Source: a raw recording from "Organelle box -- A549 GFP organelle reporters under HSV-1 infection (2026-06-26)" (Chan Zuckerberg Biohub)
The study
Live A549 human lung adenocarcinoma cells, each well carrying one GFP-tagged organelle marker, are left uninfected or given mCherry-tagged herpes simplex virus 1 (HSV-1) at MOI 3, and imaged on a spinning-disk confocal every 3 h.

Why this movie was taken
It is one field of well B3 (virus added), one of 32 infected fields with this marker; 9 uninfected fields in well A3 are the control. Top left: GFP-tagged SLC3A2, a plasma membrane marker, as a maximum projection that may not span the cells' whole depth. Top right: label-free phase reconstructed from brightfield, one plane. Bottom left: the virus's mCherry, which fills infected cells, one plane. Bottom right: Hoechst (DNA), one plane. Seven frames, at 0, 3, 6, 9, 12, 15 and 18 h after virus was added; 0.352 µm per pixel. Fluorescence is reduced in size and shown at gamma 0.7 with fixed contrast; the brightest parts can saturate. Bleaching, drift and focus are not corrected. Cells can move, divide or detach unseen between frames. Fields of one well may overlap and are not independent replicates. The field was not chosen for what it shows.

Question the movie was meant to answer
Do the plasma membrane marker, cell shape, nuclei and viral mCherry signal change over 18 h after virus is added, and if so when and in which cells?

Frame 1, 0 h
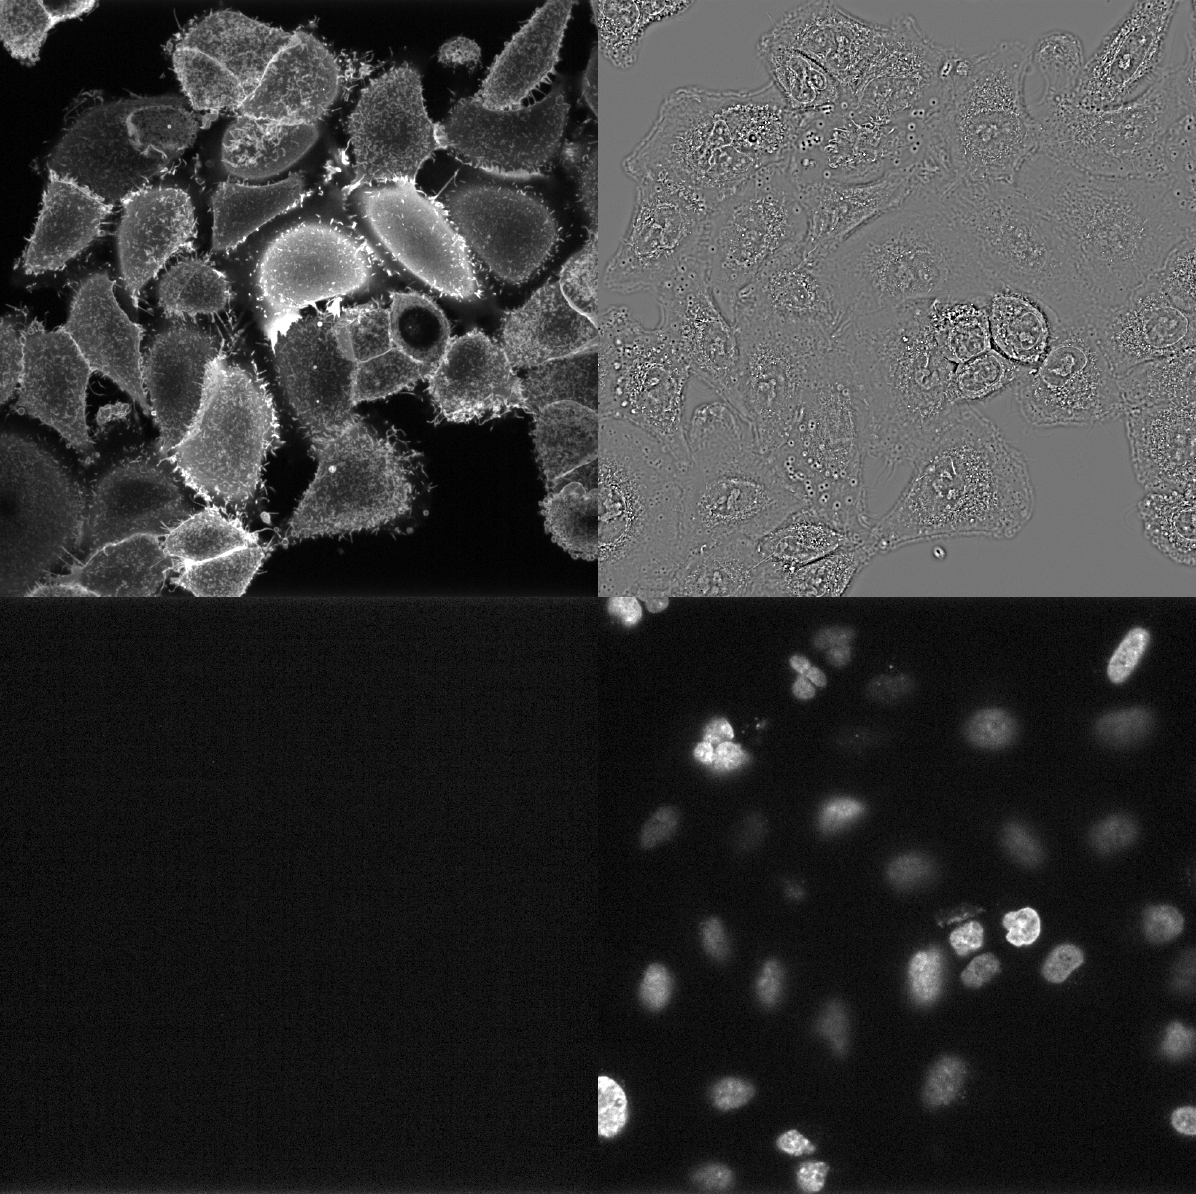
These A549 lung carcinoma cells form an attached, subconfluent epithelial sheet. Their GFP-tagged SLC3A2 (CD98hc) is the glycoprotein heavy chain that pairs with light chains such as LAT1 to carry amino acids across the plasma membrane, and it also binds β1 integrins. It outlines the cell surface, decorating short microvillus-like projections, edge spikes and shared borders; its level varies widely between neighbours, probably through uneven expression.

HSV-1 fuses with a host membrane, sends its capsid to a nuclear pore, and transcribes and replicates its DNA in the nucleus. New virions bud through nuclear and cytoplasmic membranes, so infection could alter both nucleus and surface. In other HSV-1-infected cells, CD98hc is recruited to the nuclear membrane and appears to aid nuclear egress (PMC8146395). At MOI 3, Poisson statistics predict about 95% of cells receive at least one infectious unit.

No cell shows mCherry yet, as expected before viral gene expression; this does not exclude bound virus. Most cells are flat and spread, with smooth oval nuclei. A few already have clustered or lobed nuclei, and the three small cells of the central cluster are already compact; one of them stands thick and oval over a bright, indented nucleus. These are baseline features, too early to blame on infection.

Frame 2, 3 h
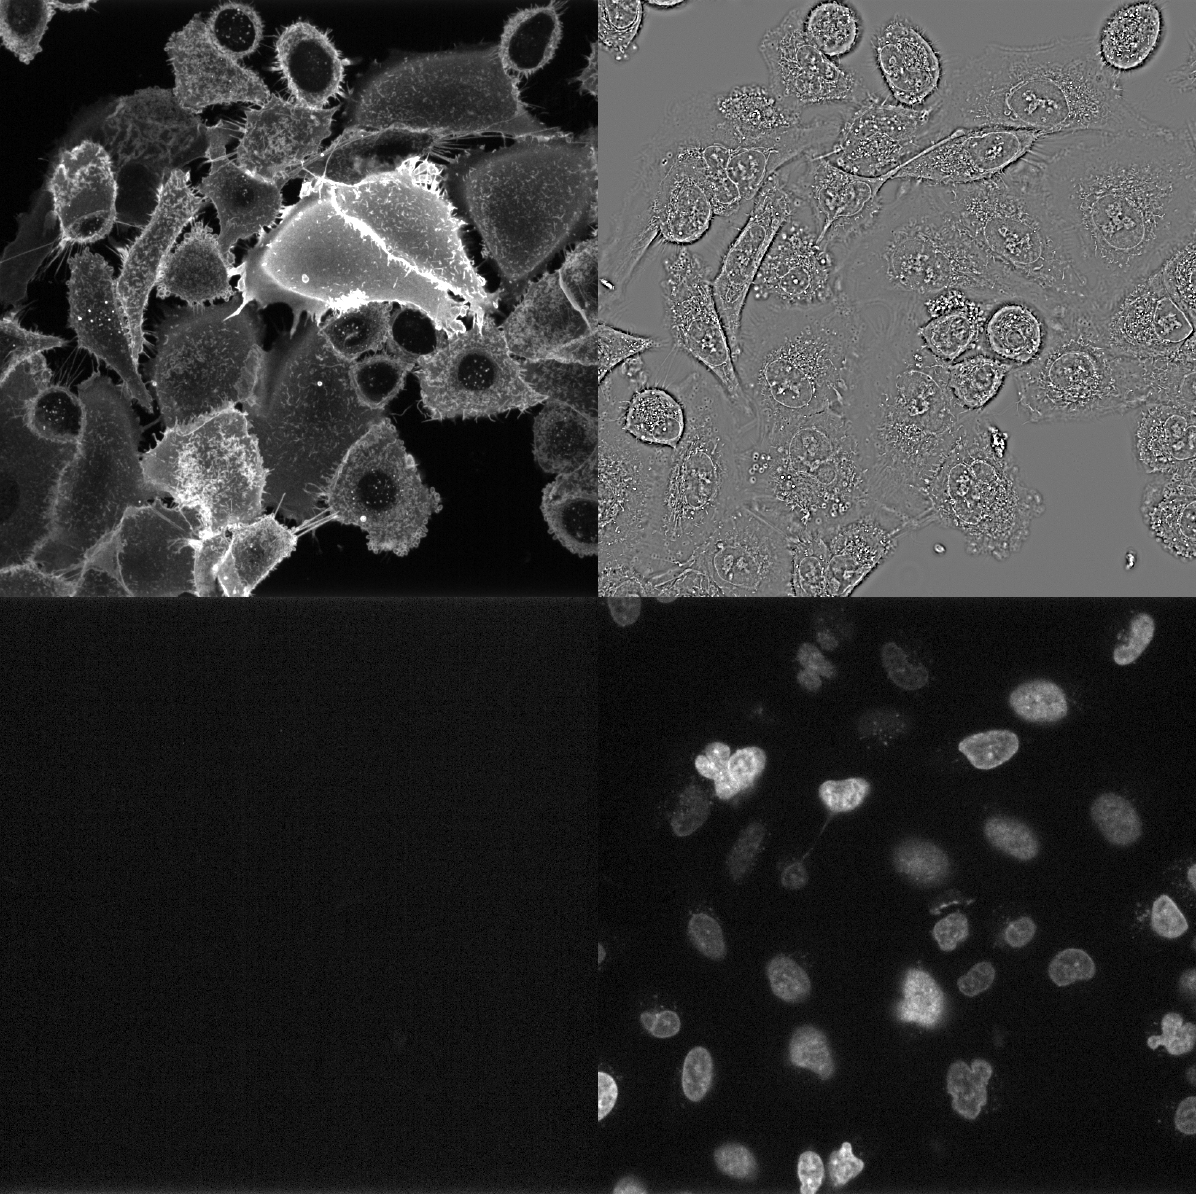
By 3 h the cells have remodelled their contacts and adhesion, but none shows viral mCherry, so reporter expression cannot yet identify infected cells. Several cells have rounded: two at the upper cluster, where the cells were flat, the spindle-shaped cell near the upper edge, and another on the left. The two flatter members of the already compact central trio have drawn up like the third and lost their straight shared borders. None of these cells has condensed chromosomes, which argues against mitosis; in uninfected fields at this time, the rounded cells were dividing or apparently just divided. Early virus-induced cytoskeletal change therefore fits, although something in the inoculum could also act. In contrast, the two brightest SLC3A2 cells, separate before, have spread into contact along an intensely labelled border, probably two apposed membranes.

Many cells now show dark nuclear areas dotted with SLC3A2 puncta. Sharper Hoechst suggests a different sampled depth, so this is not evidence of nuclear recruitment. The lower cell's nucleus, oval before, appears lobed, and a DNA thread joins two nuclei above the left-central cells, probably a chromatin bridge from an earlier faulty division.

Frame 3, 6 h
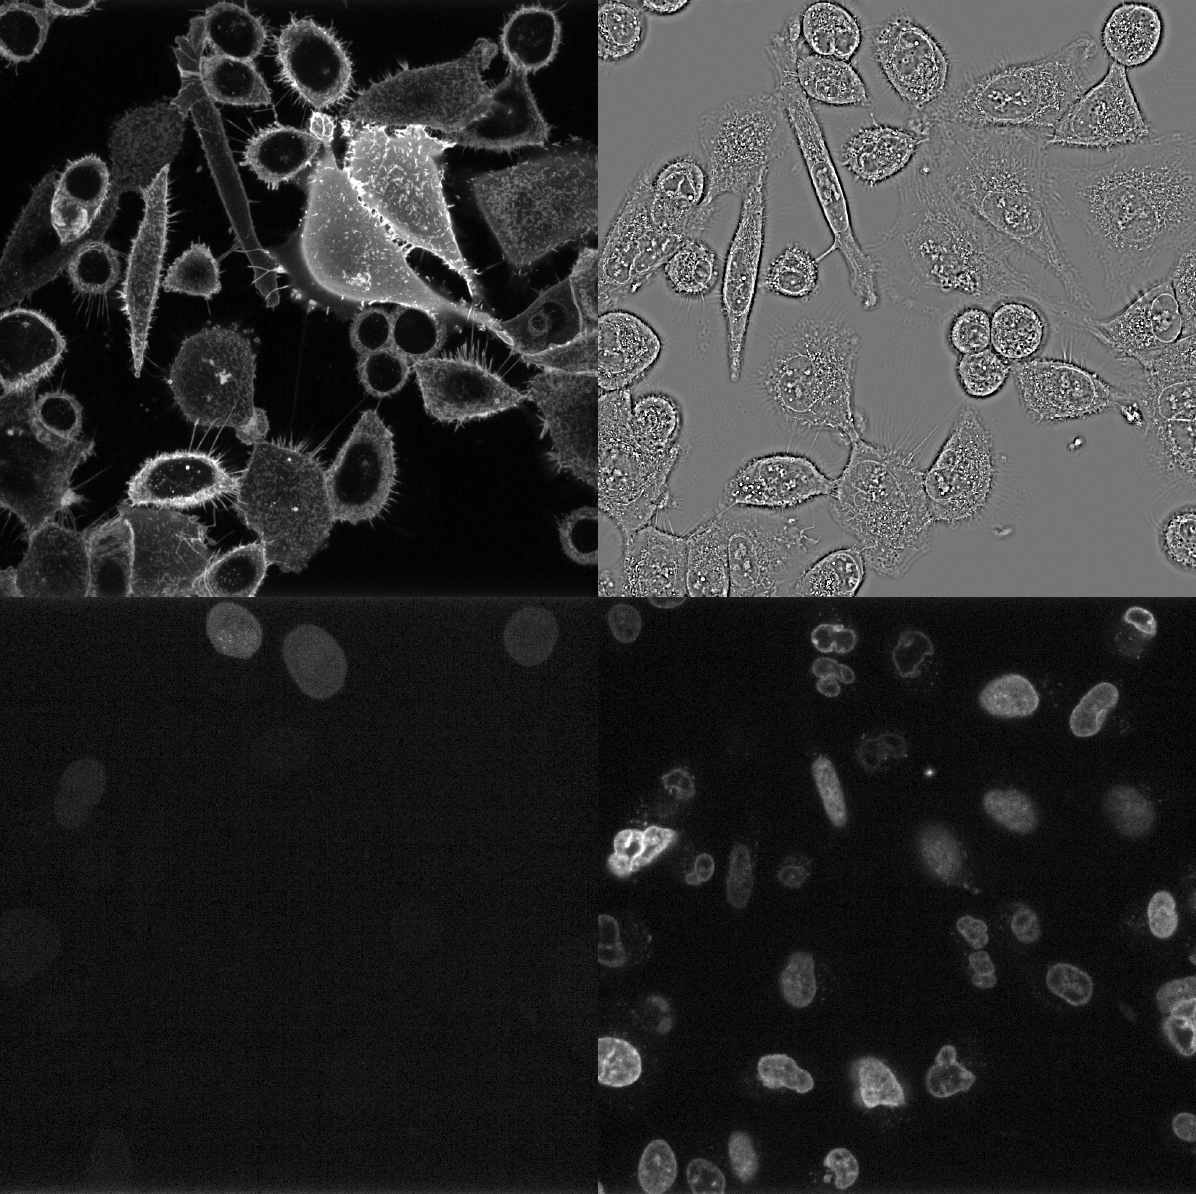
Viral gene expression is now visible. mCherry fills three rounded cells along the upper edge, is weaker in two left-hand cells, and is barely detectable in a few others. All three of the brightest had rounded by 3 h without detectable reporter, and uninfected fields show no such rounding outside division, so an early viral effect is likely. But most of the rounded central trio still lack clear mCherry, and one optical plane may miss weak signal in thin, flat cells.

In the mCherry-positive cells, DNA forms rims or lobes around dim centres, consistent with viral replication compartments pushing host chromatin to the nuclear edge. Rims also appear in reporter-faint cells: about four in ten measured nuclei are now brighter at the edge than inside, against about one in ten at 3 h and none in uninfected cells at this time.

The sheet is also breaking up. SLC3A2-labelled cells cover about half the field, down from nearly three-quarters, while uninfected sheets grew denser. Cells draw in, leaving bare gaps and fine SLC3A2-labelled processes, probably retraction fibres, and the bright pair's continuous border has opened into holes spanned by membrane bridges. Cytoskeletal contraction and weakening adhesion would explain this. SLC3A2 persists at the surface of rounded cells, with no clear nuclear-rim gathering.

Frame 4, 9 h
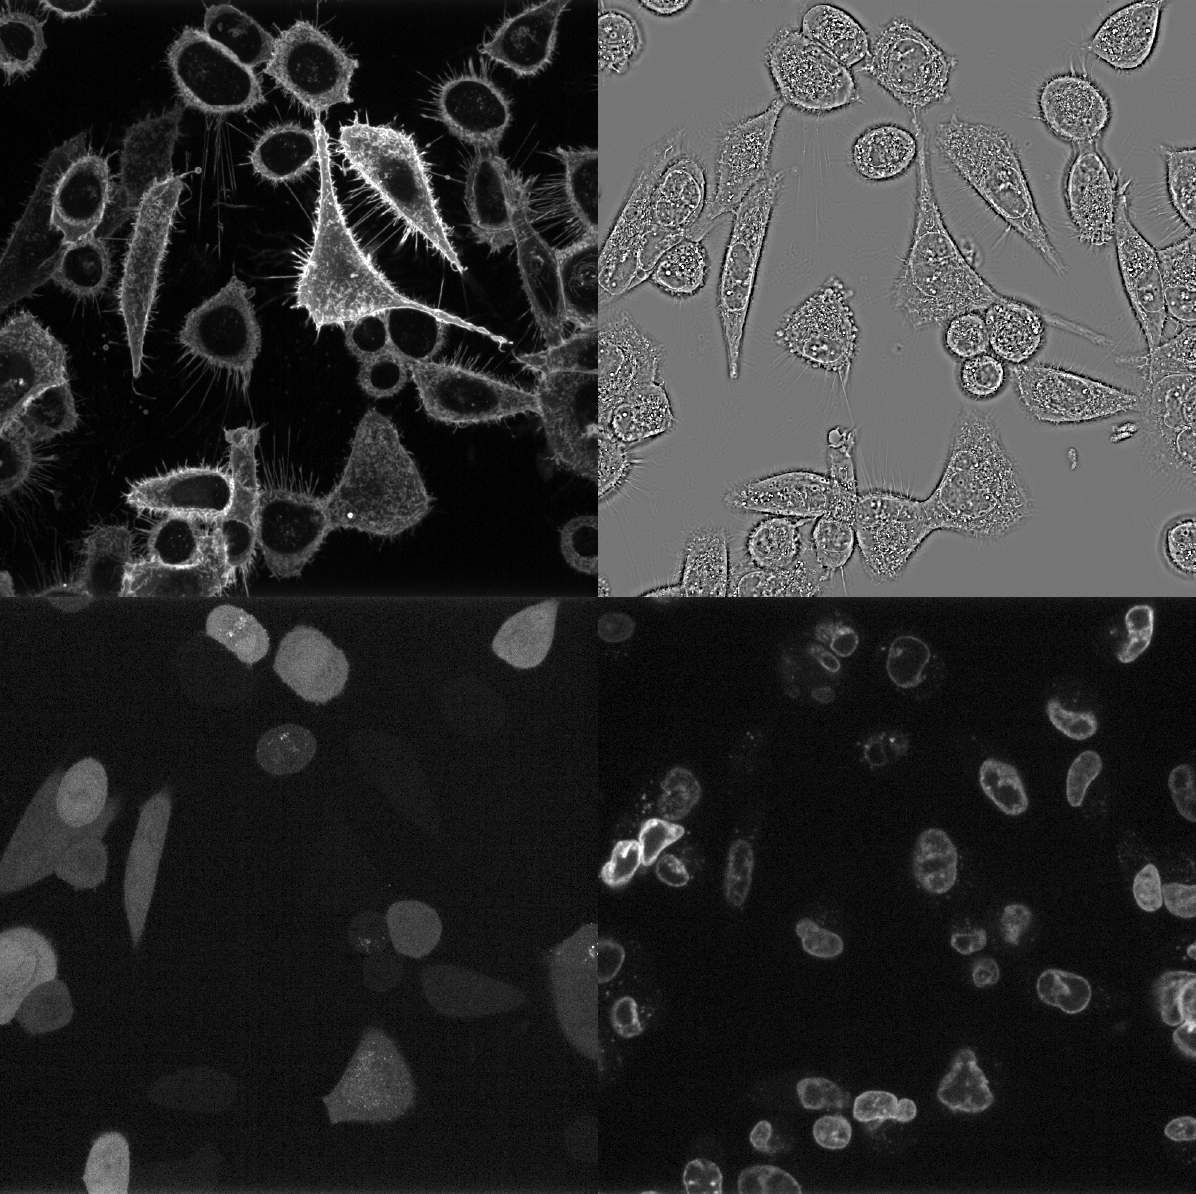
Viral gene expression is now spreading through the population out of step. The three upper-edge cells have brightened, the left-hand group, in which some cells were already faint, has become clearly positive, and mCherry newly fills the left spindle cell and one member of the central trio, while its partners remain faint. Onset in other HSV-1-infected cells can differ by more than 3 h even at MOI 5 (PMC5671993); genome dose, cell state and start of transcription could all contribute here.

Contraction is still not a reliable proxy for the reporter. The brightest SLC3A2 pair has lost contact and pulled into narrow, tailed shapes with little or no mCherry, whereas an oval lower cell has spread while becoming clearly positive; its flat neighbour rounded without detectable signal. Parallel fibres below the upper cluster probably mark where the elongated cell retracted; that cell itself can no longer be identified. Weakened adhesion with actomyosin pull fits. SLC3A2 stays mainly at the surface, probably looking brighter where membrane is bunched, with patches now visible inside one upper-edge cell.

Chromatin forms a thin rim around a dim interior in an mCherry-positive upper cell, consistent with expanding replication compartments. Similar patterns in the bright pair suggest infection ahead of detectable reporter, although their retraction also changed the nuclear plane sampled.

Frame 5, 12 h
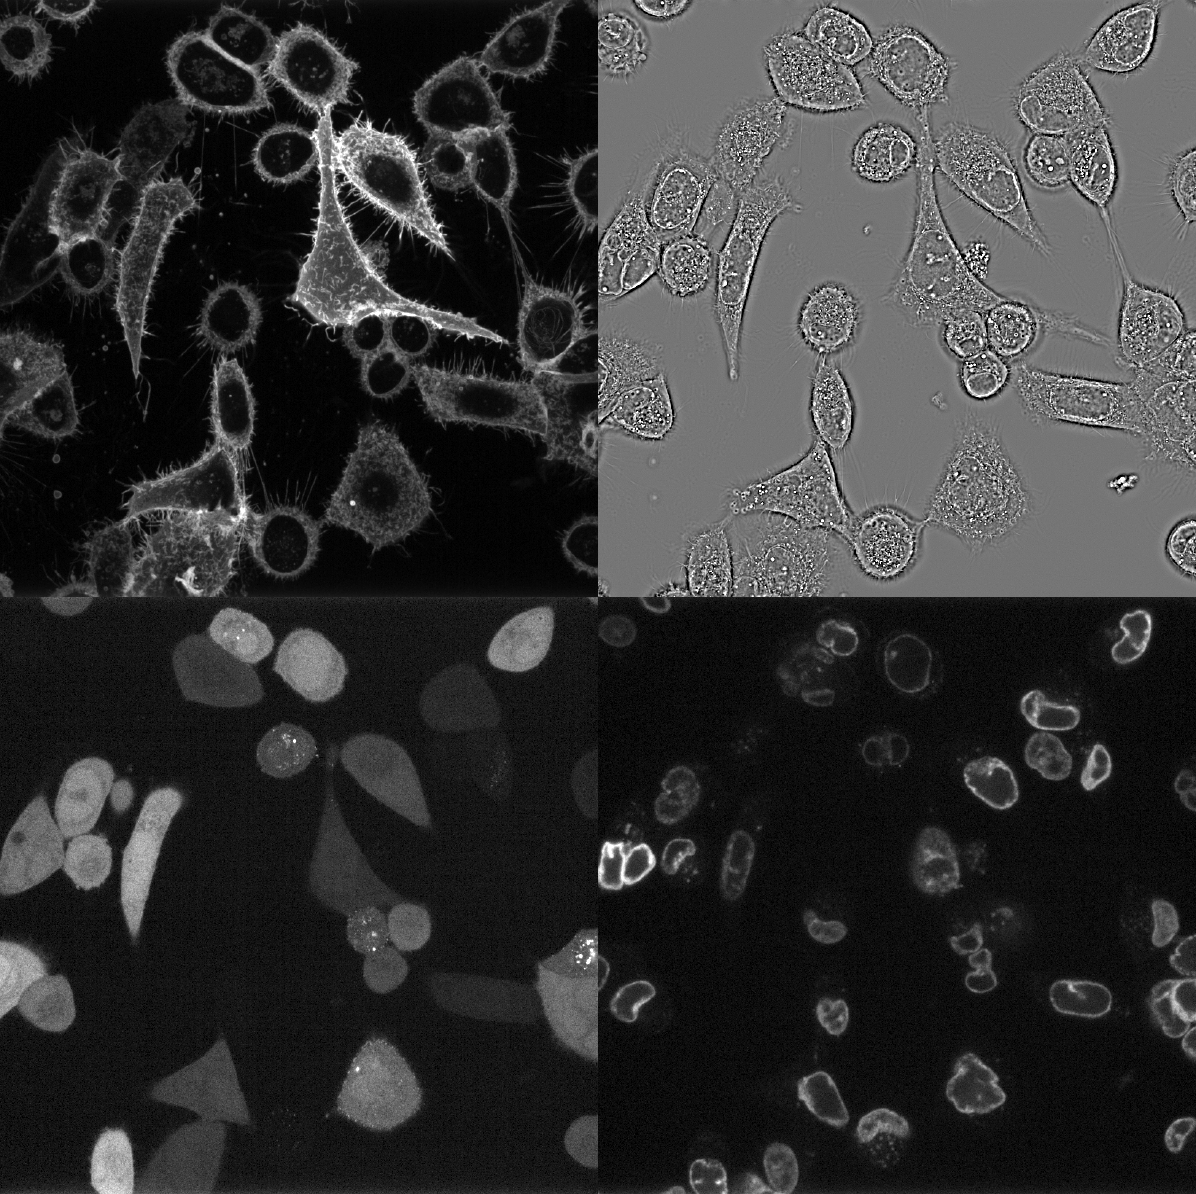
Viral gene expression has reached most of this population, with late starters catching up. mCherry is now clear in the bright SLC3A2 pair, all of the central trio and the larger cell of the upper pair, while the left-hand group and spindle cell have brightened. The bright pair had retracted, with altered chromatin, before its reporter was clear, so the idea that infection ran ahead of mCherry gains support. The central triangular cell has now rounded with no visible mCherry; early infection, low expression or an indirect effect could explain it.

Shape change is not one-way: the rounded upper-right cell has flattened as its faint mCherry strengthened. Thin chromatin rims around dim interiors are more widespread, now in about three-quarters of measured nuclei, consistent with growing replication compartments. SLC3A2 still marks surfaces and spikes, without clear nuclear-rim gathering, but irregular patches also lie within the outlines of the rounded upper cells. These cells' upper surfaces are not sampled, so internal membrane is plausible, for example endosomes or secretory compartments. mCherry puncta in several cells may be reporter accumulating in lysosomes, or autofluorescence; they cannot be read as virions.

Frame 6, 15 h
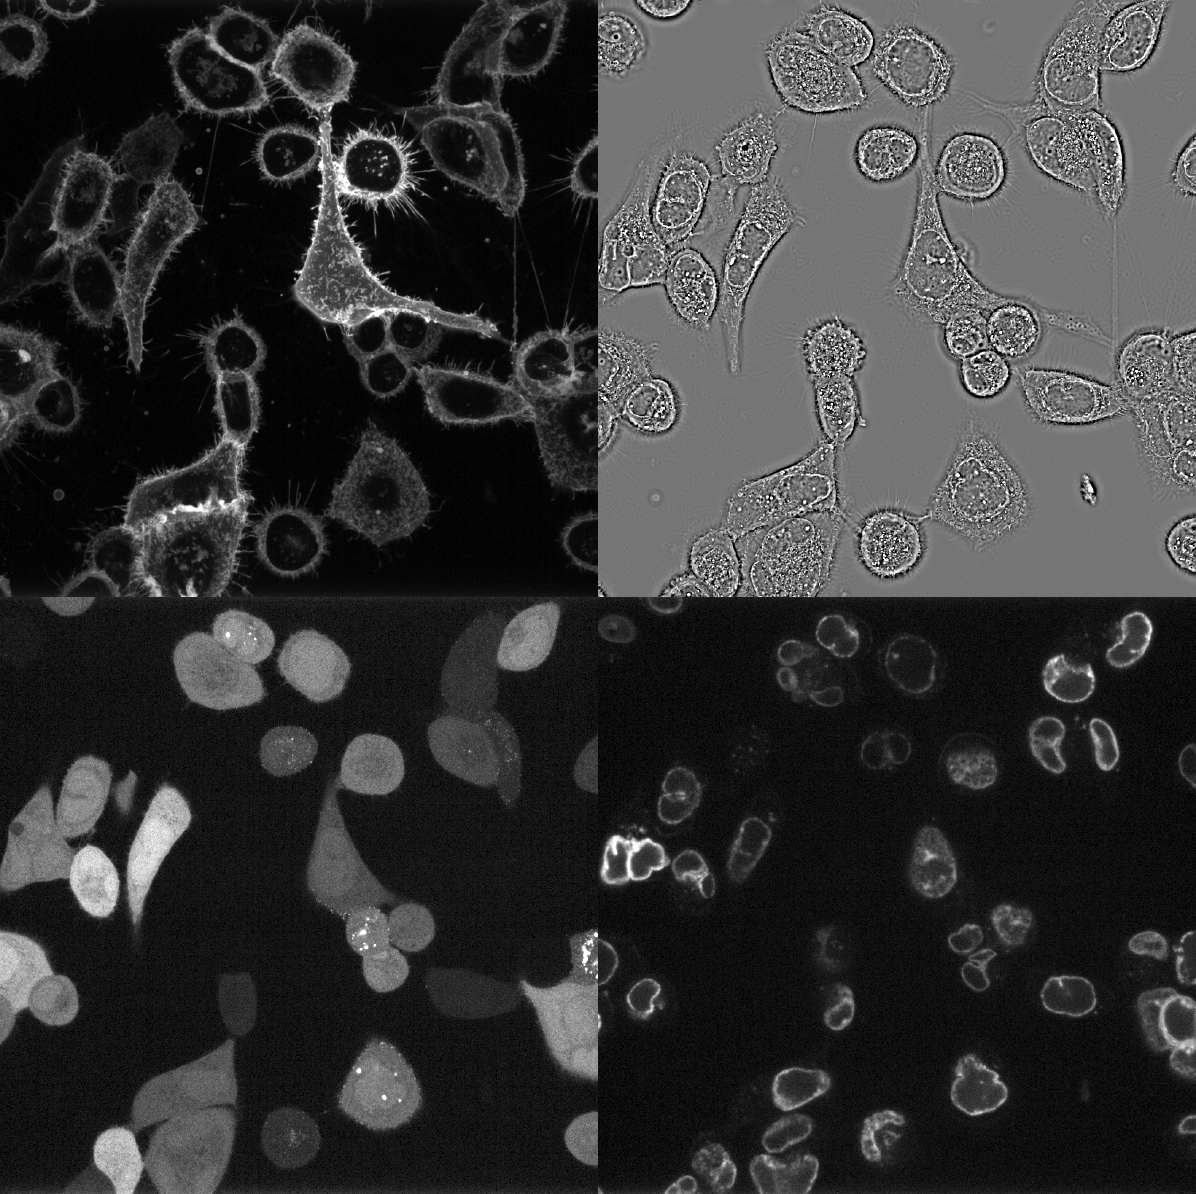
Late infection is reaching cells that lagged, and rounding and reporter expression remain only loosely linked. The smaller member of the bright SLC3A2 pair has pulled in from a tapered shape to a sphere ringed by spikes, probably microvilli and retraction fibres, while its mCherry rose. Its mottled DNA shows no metaphase plate, arguing against mitosis; its partner keeps its long tail. In the upper pair, the larger cell has brightened strongly.

The lower cell that rounded by 9 h is only now faintly positive, again placing rounding before detectable reporter. The former triangular cell is still negative and has a scalloped outline, possibly blebbing.

Adhesion is not failing everywhere: a small rounded cell at upper right has apparently spread as mCherry appeared, and two lower-left positive cells share an intense SLC3A2 border, probably apposed or folded membrane. SLC3A2 remains mainly at surfaces, without a distinct nuclear rim, but bright spots now lie inside the spiky sphere and patches inside the larger upper-pair cell, so some labelled membrane is probably internal. Some left-hand cells look dimmer in mCherry, which a shifted optical plane could explain.

